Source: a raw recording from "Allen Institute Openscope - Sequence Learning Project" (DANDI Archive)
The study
Head-fixed mice on a running wheel passively watch three 2 s natural movie clips (A, B, C) while two-photon microscopy images four visual cortical areas at two depths each. Random-order sessions come before and after training on the fixed sequence A-B-C. The project asks whether cortical neurons come to predict a learned sequence, and whether this is common to several areas.

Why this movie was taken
It is one routine excerpt of many, not chosen for its content. Awake female mouse 688425 (Cux2-CreERT2;Camk2a-tTA;Ai93, GCaMP6f in upper-layer excitatory neurons) had 3 earlier training sessions on record. Lateromedial visual cortex (LM), one plane 275 µm deep, 21 min into a random-order session. Left: fluorescence. Right: dF/F against each pixel's median in this clip, 0% black to +84% white; flickering speckle is noise. 142 frames, about 0.42 s apart (4 raw frames averaged), 0 to 59.32 s; 1.21 µm pixels. Motion-corrected and smoothed. Stimuli change every 2 s; onsets (s): C -1.2, 0.8, 14.8, 16.8, 22.8, 24.8, 26.8, 46.8, 56.8; B 2.8, 18.8, 28.8-34.8 (four), 38.8, 42.8, 44.8, 50.8, 52.8; A 10.8, 20.8, 36.8, 48.8, 54.8, 58.8; grey 4.8, 6.8, 8.8, 12.8, 40.8. The mouse runs throughout (3 s means 10-21 cm/s).

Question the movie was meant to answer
Which cells, if any, brighten, when, and is there any relation to the clips, grey screen or running?

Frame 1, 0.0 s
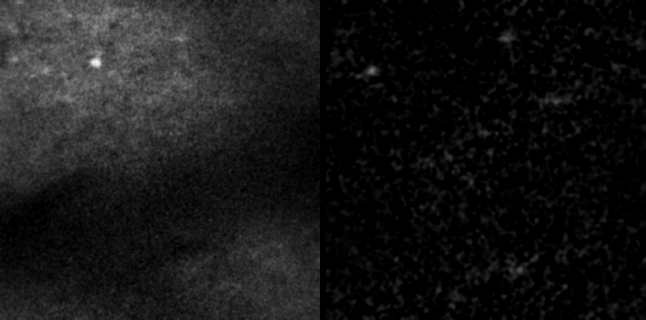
These are upper-layer excitatory neurons of lateromedial visual cortex, a higher area that receives input from primary visual cortex and passes signals on through local and long-range connections. When a neuron fires, calcium enters through voltage-gated channels and binds GCaMP6f, which brightens quickly and fades over several hundred milliseconds; each 0.42 s frame therefore reports recent spiking without resolving single spikes. Neurons here could be driven by the content of clips A, B or C, by clip changes, by grey, or by running and arousal. Because clip order is random, a response locked to one clip would suggest visual tuning, while learned expectation would be harder to isolate, especially in a single minute.

At the start, clip C has been on for 1.2 s, the mouse is running, and the population is mostly quiet. Two small spots stand modestly above their medians, matching faint spots in the fluorescence image, and are probably cells with recent activity. The brightest cell in the fluorescence image shows no matching dF/F rise, so it is near its usual level, perhaps from high indicator expression or sustained calcium. The dark band across the tissue is probably the shadow of an overlying blood vessel, where activity would be hard to detect.

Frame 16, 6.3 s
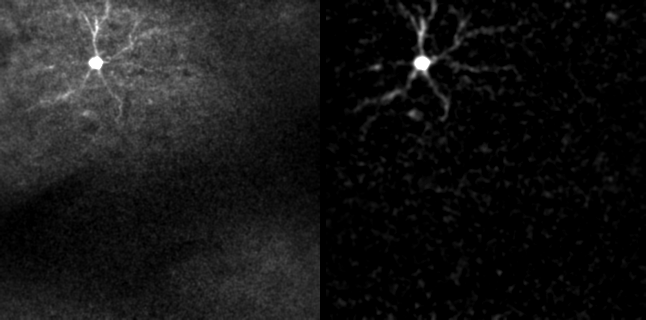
The bright neuron that sat at its usual level in the first frame has now fired strongly, probably in a burst. It is flat at 5.5 s, begins to brighten at 5.9 s, 1.1 s into grey, and by 6.3 s its soma exceeds the display range and its dendrites stand out for roughly 100 µm. Calcium throughout the arbor fits spikes back-propagating into the dendrites and opening voltage-gated channels there, perhaps with synaptic NMDA-receptor entry. This large rise shows that its resting brightness was not indicator saturation. Most other cells stay quiet, which argues against a population-wide discharge, though one about 60 µm away rises from 5.5 to 5.9 s, just ahead of it.

The firing falls within grey, with more grey to follow, and the mouse was already running, so neither a clip nor running onset explains it simply. Clips engage other cells. At 2.1-2.5 s, late in C, a cell about 80 µm away is active with a weaker one across the vessel shadow, which had also glowed at 0.4 s, 1.6 s into the previous C. At 3.8 s, 1.0 s into B, a cell just beside the bright neuron peaks together with one about 140 µm away; the nearer had mostly faded by 5.0 s. One or two occurrences cannot establish tuning.

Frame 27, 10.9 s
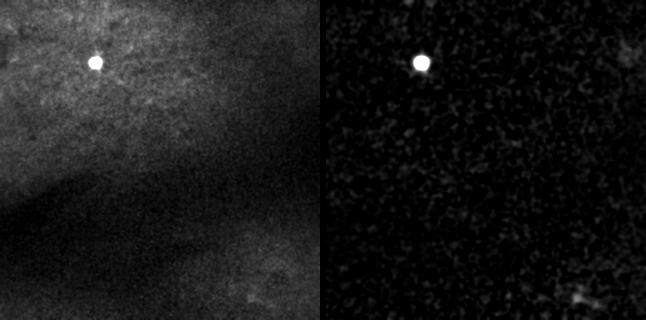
The bright neuron keeps firing through the grey period, with two further bursts. Its dendrites dim at 6.7 s and relight brightly across the arbor at 7.2 s, nearly darken by 8.4 s, and brighten again from 8.8 s to a peak at 9.3 s, so new spikes must have reloaded them with calcium each time. They then fade, and by 10.9 s little but the soma stands out. Thin dendrites probably clear faster because they have more membrane per volume for calcium pumps. The soma stays beyond the display range, so its own decay is hidden there.

Three bursts about 1 to 2 s apart within one unbroken 6 s of grey suggest a source tied to the grey screen, or a spontaneous or arousal-driven one, not a clip. The screen did not change between consecutive greys, so the later bursts are not simple responses to grey onset.

A cell at the edge of the field beside the vessel shadow rises at about 8.0 s, between the second and third bursts, and fades slowly. Another cell across the shadow is brighter at 10.9 s, but it was faintly active at 10.1 s, before clip A began at 10.8 s, so A need not have triggered it.

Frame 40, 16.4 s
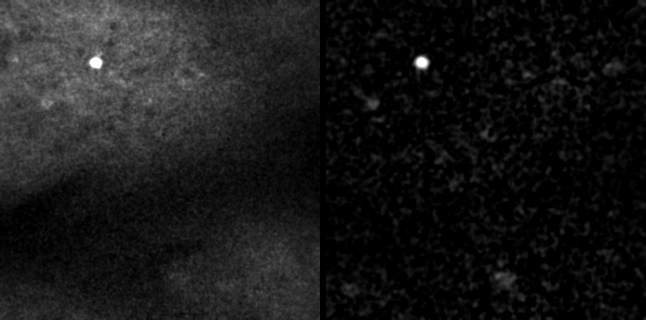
The bright neuron unloads calcium slowly, then fires once more, weakly, as grey ends. Its soma shrinks from 10.9 s to about 14 s through clip A and grey, swells again at 14.7-15.1 s with a faint return in the dendrites, and then resumes its decline. This small reload begins around the end of grey, about when C starts at 14.8 s, so late grey and the switch to C cannot be separated, but it keeps the grey-related explanation alive. The decline is slow for GCaMP6f, so sparse continued spikes, of which this may be a visible case, or heavy calcium buffering probably prolong it.

Other neurons fire briefly and separately. About 80 µm away, one is dark at 11.8 s, bright at 12.6 s, late in A, still bright at 13.0 s and nearly gone by 13.5 s, with a weaker, distant partner. This could reflect late-clip content; the next A, at 20.8 s, will test it. Two neighbours of the bright neuron are active at 14.7 s, too early to credit to C.

At 16.4 s, 1.6 s into C, the two cells that were active late in C at 2.5 s are faintly lit again at the same positions, the first repeat of a clip response. Such sparse, unsynchronised activity during steady running argues against a shared running signal.

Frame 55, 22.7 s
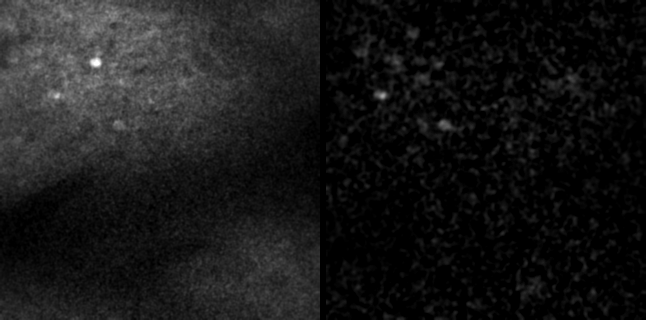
The bright neuron has returned close to its usual level, while other neurons repeat responses locked to clip content. Its soma drops out of saturation by about 18 s and is barely above its median by 21.9 s, with no clear rebound after the one at 14.7-15.1 s. This favours slow calcium clearance or buffering, though sparse spikes remain possible. It shows no burst during C, B or A despite continued running.

The cell about 80 µm away that was active at 2.5 and 16.4 s is dark at 17.7 s, strong by 18.1 s and strongest at 18.5 s, and almost dark by 19.4 s. The cell across the vessel shadow repeats with it, more weakly. All three occasions fall 1.3-1.7 s into clip C at the same positions, so late-C tuning is now likely; the Cs starting at 22.8, 24.8 and 26.8 s will test it. A third cell, about 105 µm from the bright neuron, joins at 18.5 s.

At 22.7 s, 1.9 s into A, two cells have risen since 21.9 s. One is the cell that fired at 12.6 s, 1.8 s into the previous A, now weaker, so it too probably follows clip content. The other, about 60 µm from the bright neuron, is new.

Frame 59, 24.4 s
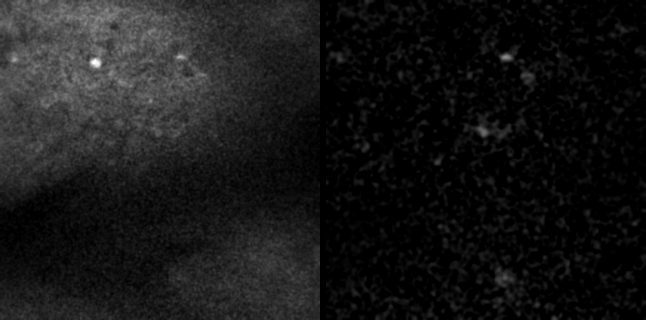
Different small groups of neurons take turns firing as clip A gives way to C, and late in C part of the late-C set returns. The two late-A cells are dark by 23.1 s, so their firing was brief. Two other cells close to the bright neuron are active then, about 0.3 s into C, and they are quiet by 23.6 s. They sit at different places from the neighbours active near C onset at 14.7 s, so C onset has no fixed responders here.

One cell about 125 µm from the bright neuron rises weakly and alone at 24.0 s, 1.2 s into C. At 24.4 s, 1.6 s into C, the cell across the vessel shadow glows again in the same place as in all four earlier showings, and so does the cell about 105 µm from the bright neuron that joined at 18.5 s. The strong late-C cell, however, stays dark. The same moment of the clip therefore recruits a partly different set each time. In mouse primary visual cortex, movie responses likewise come as sparse, well-timed but stochastic firing episodes (PMC8397750).

Such a relay probably reflects neurons tuned to different moments of the movie. The bright neuron shows no new burst.

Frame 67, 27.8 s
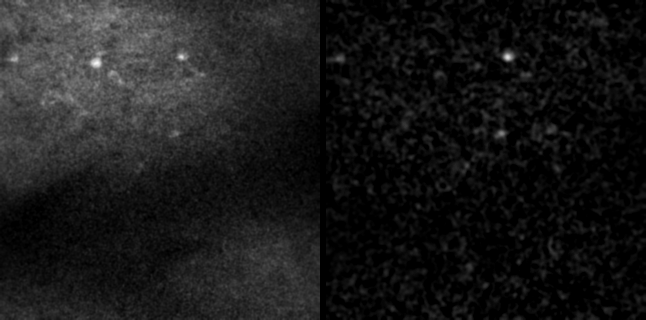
Back-to-back showings of clip C draw a partly repeating set of neurons, which strengthens late-C tuning but shows that response size varies from trial to trial. The cell across the vessel shadow glows at 26.5 s, 1.7 s into C, in the same place as before, and the strong late-C cell responds only weakly, at 26.1 s. A cell about 130 µm from the bright neuron and a neighbour of the bright neuron are active at 24.8 s, too close to the new onset to be driven by it, weaken by 25.7 s, and are strong again by 26.1-26.5 s. Both probably favour the clip's end.

Another neuron goes from dark at 25.7 s to beyond the display range at 26.1 s, 1.3 s into C. It is the cell that rose weakly at 24.0 s, 1.2 s into the previous C, so its timing repeats while its gain differs several-fold. A cell about 100 µm from the bright neuron fires strongly at 25.7-26.1 s, without a match in earlier Cs.

A further cell peaks at 27.3 s, early in the next C, but was already active at 26.5 s. It is the cell that fired late in C at 18.5 and 24.4 s, so its firing here outlasts the clip change. The bright neuron shows no new burst.

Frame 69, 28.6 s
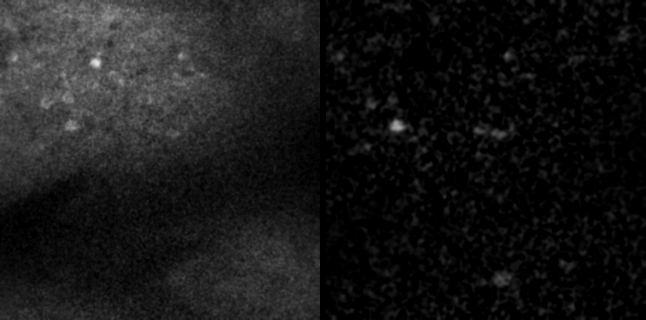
Late in the third C in a row, firing passes again from one small set of neurons to another, and the late-C set returns. The neuron that was brightest at 27.8 s is already weak by 28.2 s, when the strong late-C cell fires, 1.4 s into C, at the same position as at 2.5, 16.4 and 18.5 s. It is faint by 28.6 s, as a different cell about 40 µm from it becomes the strongest responder, 1.8 s into the clip. This second cell lies about 85 µm from the bright neuron and had been weakly active late in C near the start of the minute.

Across the vessel shadow, the weaker late-C cell is active at 28.6 s. It has now glowed 1.6-1.8 s into every one of the seven C showings so far and not late in any other stimulus, so it is probably driven by a particular moment of the clip. The fast hand-offs suggest cells driven by successive movie content. The coming run of Bs offers a contrast. The bright neuron stays at its usual level.

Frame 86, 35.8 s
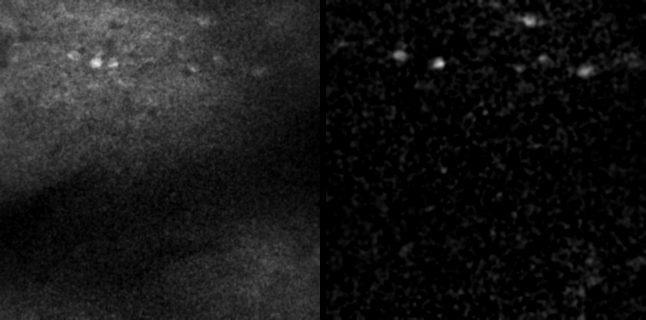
The network goes mostly quiet through the repeated B clips after an early carry-over, then several neurons fire together during the fourth. The strong cell of 28.6 s keeps rising and peaks at 29.0 s, 0.2 s into the first B, when a cell near the edge of the field also fires. Both fall by 29.4 s, and the first is only a trace at 29.9 s. The late-C cells stay dark late in these Bs, which favours C content over a general end-of-clip response. Two cells at the field's edge are active at 31.1 s and fade; another, about 65 µm from the bright neuron, fires at 34.5 s, 1.7 s into the third B.

At 35.8 s, 1.0 s into B, two neighbours flank the bright neuron and several cells farther away have risen. One neighbour and one distant cell occupy the same positions as the pair that fired together at 3.8 s, also 1.0 s into B. Their shared timing suggests that this moment of B drives them. Yet they were nearly silent at similar points in the first three Bs of this run, so B alone is not sufficient, and simple adaptation would predict weaker, not stronger, later responses. A shared input or brain-state fluctuation probably sets whether they respond. The bright neuron itself shows no burst.

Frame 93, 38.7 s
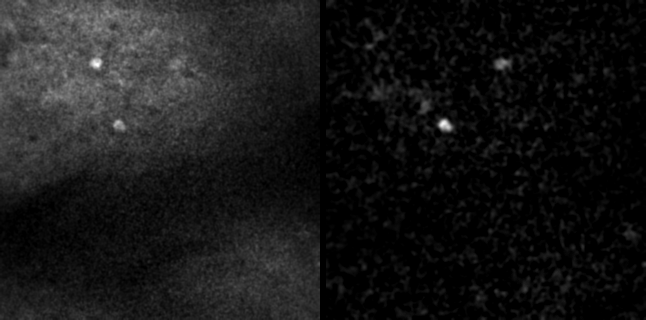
Late in clip A the late-A neuron fires again, after the joint event during B broke up quickly. Of the cells active at 35.8 s, the more distant ones are weak or gone by 36.2 s, and so is one neighbour of the bright neuron, so this was brief co-firing, not a lasting rise in excitability. The other neighbour outlasts them, peaking at 36.2 s, dipping and rising again at 37.4 s, dark at 37.9 s and active at 38.3 s. Firing across both B and A suggests broad or state-dependent drive. At 36.6 s, 1.8 s into B, the cell that fired late in the previous B at 34.5 s is active again at the same position, a first hint of late-B tuning.

By 38.7 s, 1.9 s into A, a cell about 80 µm from the bright neuron jumps from baseline to strong activity. It is the same cell that fired at 12.6 and 22.7 s, 1.8 and 1.9 s into A, and it lies about 90 µm from the strong late-C cell, so the two are distinct. This third response in as many As makes late-A tuning likely. Its weaker partner is a different cell from the one at 12.6 s. The bright neuron shows no burst.

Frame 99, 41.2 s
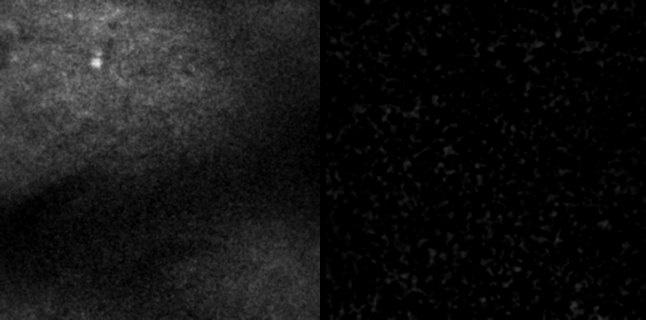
The late-A neurons stop firing as clip B begins, and brief activity passes to cells elsewhere before the network falls nearly silent. The strong late-A cell dims by 39.1 s and is almost at baseline by 39.5 s, consistent with GCaMP6f decay after a short burst. Its distant partner is still bright at 39.1 s, perhaps from a few more spikes.

At 39.5 s, 0.7 s into B, a cell at the edge of the field beyond the bright neuron jumps up from baseline, then fades over about a second. The same cell had risen weakly 0.8-0.9 s into two earlier Bs, at 31.6 and 33.7 s, so it may follow early B content. A cell only about 15 µm from the bright neuron fires at 40.4 s, 1.6 s into B, and is dark by 40.8 s, when a different neighbour glows faintly. That second neighbour, not the first, is the one that fired 1.0 s into B at 3.8 and 35.8 s, and this weak glow comes a second later in the clip, so its link to B is loose.

By 41.2 s, 0.4 s into grey, no cell stands out. The bright neuron shows no burst so far, and grey onset evokes no visible response despite running.

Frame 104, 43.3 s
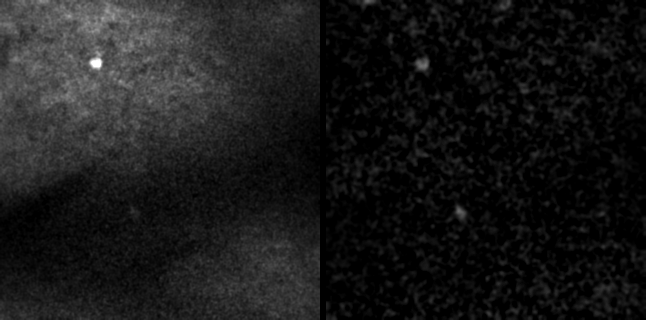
The bright neuron fires a new burst as grey gives way to clip B, its first since its long decline ended. Its soma is near baseline at 42.5 s, then bright with short stretches of dendrite at 42.9 s, 0.1 s after B onset. Given that timing and the frame averaging, late grey and the onset itself cannot be separated. The small reload at 14.7-15.1 s also came at the end of a grey, and the large bursts all fell inside grey, so every grey slot so far has had a burst within it or at its end. Earlier B onsets drew none. This makes a grey-related drive the best explanation. By 43.3 s the dendrites have faded and the soma has clearly dimmed. After this smaller burst calcium falls quickly, so the earlier slow decline probably reflected a much larger load or continued spikes, not buffering alone.

Grey is not silent for other cells: one about 60 µm away jumps up at 42.1 s, 1.3 s into grey, and is faint by 42.9 s. It is the cell that rose at 5.5-5.9 s, about a second into the grey that followed an earlier B, so it too may signal loss of the clip. At 43.3 s a cell within the vessel shadow lights up, so strong activity there is detectable after all.

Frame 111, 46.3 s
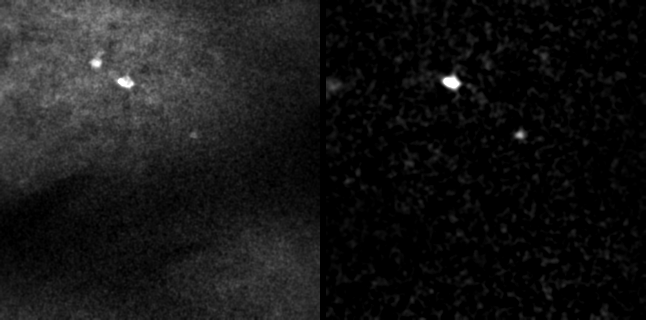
A neuron roughly 40 µm from the bright one now fires a strong burst, 1.5 s into the second of two consecutive B clips. It is faint at 45.9 s and beyond the display range at 46.3 s, so calcium rose steeply within one frame interval. A smaller cell farther away fires alongside it. The strong cell had no comparable response late in the previous B, so if B drives it, the response is unreliable.

Three other cells give better evidence of B timing. A weak one, also part of the joint event 1.0 s into B at 35.8 s, is active at 43.8 s, 1.0 s into B, dark at 44.6 s, and active again at 45.4-45.9 s, 0.6-1.1 s into the next B. An edge cell, not the one active at 39.5 s, peaks at 43.8 s and repeats faintly at 45.9 s, at the same point of the clip. At 44.6 s, 1.8 s into B, the cell that fired late in B at 34.5 and 36.6 s fires again.

Selectivity has limits: the late-A cell fires at 45.0 s, just after a B-to-B switch and far from any A. The bright neuron returns near baseline by 44.6 s, under two seconds after its burst, which supports ordinary clearance of a smaller calcium load. The shadow cell is dark by 43.8 s.

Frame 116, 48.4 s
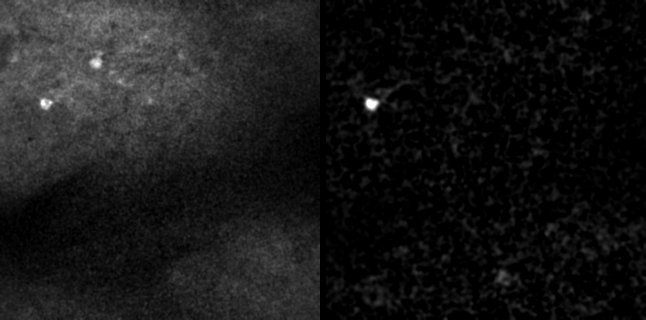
Clip C returns after an 18 s absence, and late in it the strong late-C cell and its weak partner fire together again. At 48.4 s, 1.6 s into C, the neuron about 80 µm from the bright one jumps from baseline to beyond the display range, and the cell across the vessel shadow glows weakly. Positions and timing match 2.5, 16.4 and 18.5 s, and both also fired late in C at 28.2-28.6 s. Neither had fired comparably late in the intervening Bs, A and grey, which favours late-C tuning over a slow drift in brain state. A thin process about 50 µm long lights faintly beside the strong soma, probably a dendrite loaded by back-propagating spikes.

The cell that burst at 46.3 s is still strong at 46.7 s and weak by 47.1 s. At 46.7 s, 1.9 s into B, the late-B cell fires more strongly than at 44.6 s. At 47.1 s the neighbour of the bright neuron that fired in B at 3.8 and 35.8 s is strongest; it was already active at 46.7 s, before C, so C did not start its response. The bright neuron shows no burst.

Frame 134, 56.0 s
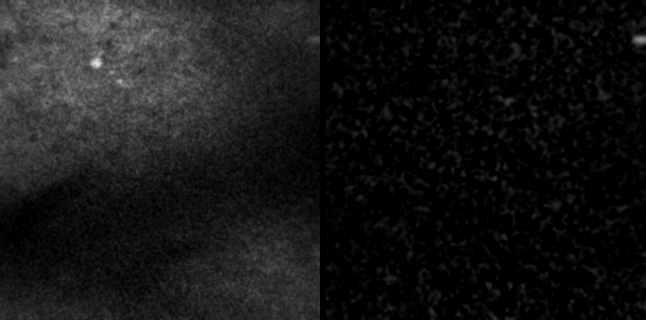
A neuron about 65 µm from the bright one fires late in two consecutive B clips, extending a run that makes late-B tuning as convincing as late-A or late-C. It is moderate at 52.2 s and beyond the display range at 52.6 s, 1.8 s into B; it dims by 53.4 s, rises again at 54.3 s and exceeds the range at 54.7 s, 1.9 s into the next B. It is the cell that fired late in B at 34.5, 36.6, 44.6 and 46.7 s, and it has not done so late in A, C or grey. It was nearly silent late in the first four Bs, so its gain has grown over the minute, perhaps through brain state or repeated exposure. A second cell about 40 µm from the bright neuron, which burst late in B at 46.3 s, joins moderately at 52.2 and 54.3 s. Earlier in the clip, at 51.7 s, the cell that marked 1.0 s into B at 35.8 and 43.8 s fires again, more strongly.

The strong late-C cell has emptied of calcium by 49.6 s. Around 50.5 s, 1.7 s into A, the late-A cell stays dark, so its response is unreliable. By 56.0 s, 1.2 s into A, the B-active cells are dark and only a cell at the field's edge stands out. The bright neuron shows no burst.

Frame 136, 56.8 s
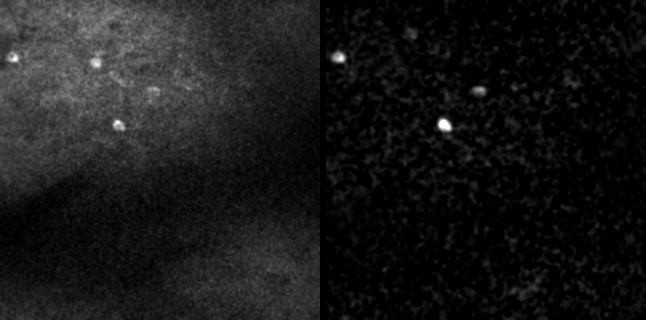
Late in clip A, neurons again fire in quick succession, and the late-A cell returns after its failure in the previous A. At 56.4 s, 1.6 s into A, a neuron about 80 µm from the bright one jumps from baseline to beyond the display range. By 56.8 s it has lost most of its signal, as expected if a short burst ended and calcium was being cleared.

The late-A cell, also about 80 µm from the bright neuron, is only faintly active at 56.4 s and exceeds the display range at 56.8 s. It is at the same position as at 12.6, 22.7 and 38.7 s, so it has now fired near the end of four of five As. Its rise began before the switch to C at 56.8 s, so C did not start it. A third cell, about 100 µm away on the other side and not visible at 56.4 s, also brightens at 56.8 s. The same cell fired strongly in the middle of a C at 25.7 s, so it is not specific to A.

The cell at the field's edge fades. The bright neuron shows no burst, so its neighbours' firing does not visibly recruit it.

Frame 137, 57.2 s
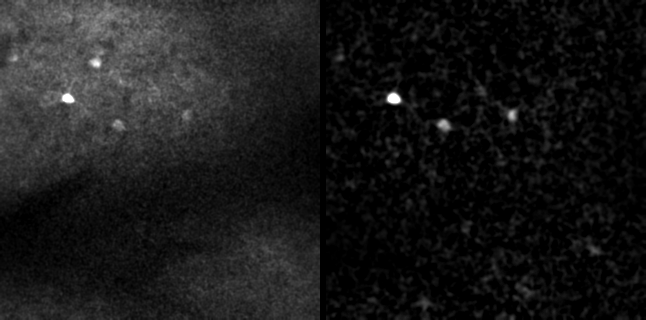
Firing passes to new neurons just after clip A gives way to C, while the late-A cells fall quiet. About 55 µm from the bright neuron, a cell jumps from baseline to beyond the display range by 57.2 s, 0.4 s into C. So steep a rise suggests a burst. Early C content could drive it, since visual input reaches cortex within about 0.1 s: the same cell fired more weakly at 27.3 s, 0.5 s into another C. It stayed dark early in most other Cs, so the response is unreliable, and spontaneous firing remains possible.

A better early-C candidate lies about 80 µm beyond the late-A cell. It rises moderately at 57.2 s and had done so 0.3-0.5 s into several earlier Cs, at 1.3, 25.2, 27.3 and 47.1 s, mostly weakly. It is not the partner that was bright just after A ended at 39.1 s. Early and late moments of C thus seem to have their own cells.

The strong late-A cell has dimmed but remains clear, while the edge cell that brightened at 56.8 s is almost at baseline, so its firing was brief. The bright neuron shows no burst.

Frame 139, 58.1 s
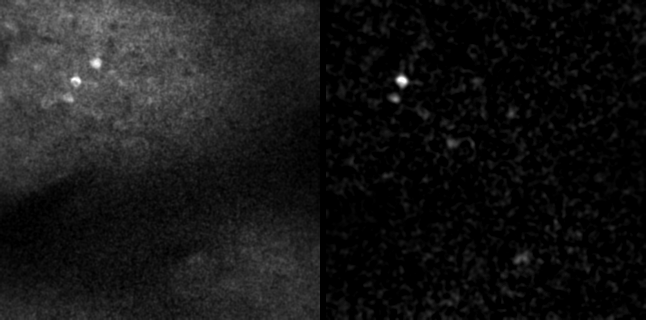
Firing moves on through clip C, ending with a neuron about 30 µm from the bright one, while the cells active around the A-to-C switch unload calcium. This neuron is at baseline at 57.6 s and beyond or near the top of the display range by 58.1 s, 1.3 s into C, so it probably fired a burst. Its raw fluorescence forms a small ring, as expected when GCaMP is kept out of the nucleus. About 25 µm away, the early-C cell is still strong at 57.6 s but only moderate by 58.1 s, consistent with clearance after a burst.

At 57.6 s, 0.8 s into C, a cell about 70 µm from the bright neuron and another across the vessel shadow rise together, and both are weak by 58.1 s. The one across the shadow lies about 30 µm from the late-C cell there, so it is a different neuron and leaves the late-C timing untouched. Neither had a clear match at this point in earlier Cs. The late-A cell has nearly gone dark, and the early-C cell beyond it is fading. The strong late-C cell has not fired. The bright neuron shows no burst.

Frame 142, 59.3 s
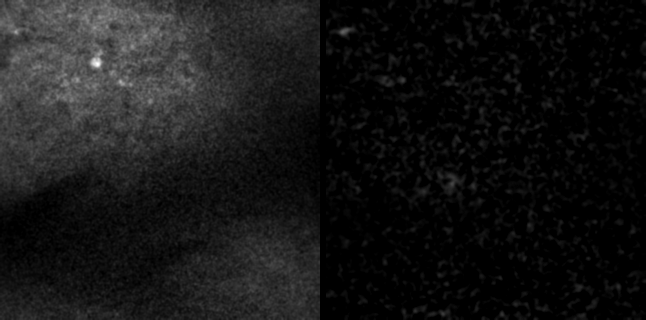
The neuron about 30 µm from the bright one keeps its calcium high until 58.5 s, 1.7 s into C, then clears it quickly. It remains near the top of the display range there, probably through further spikes, but is weak by 58.9 s and almost at baseline by 59.3 s. This steep fall, about when A replaces C, fits loss of clip drive, though a burst ending by chance would look the same. It did not fire in earlier Cs. The early-C cell beside it is faint at 58.5 s and then dark.

Across the vessel shadow, the weak late-C cell glows at 58.5 s at its usual place and time. It has now responded 1.6-1.8 s into all nine C showings and late in no other stimulus, so its late-C tuning is reliable. The strong late-C cell does not fire, as in two earlier Cs, so its drive or excitability varies more. By 59.3 s, 0.5 s into A, the network is nearly silent except for a weak cell at the field's edge.

The bright neuron shows no burst. Over the minute, every burst it fired came during grey or at its end, and every grey slot had one. Other cells fired sparsely at repeatable moments of particular clips. Steady running does not explain these brief, cell-specific events, and one minute of random order does not test learned expectation.

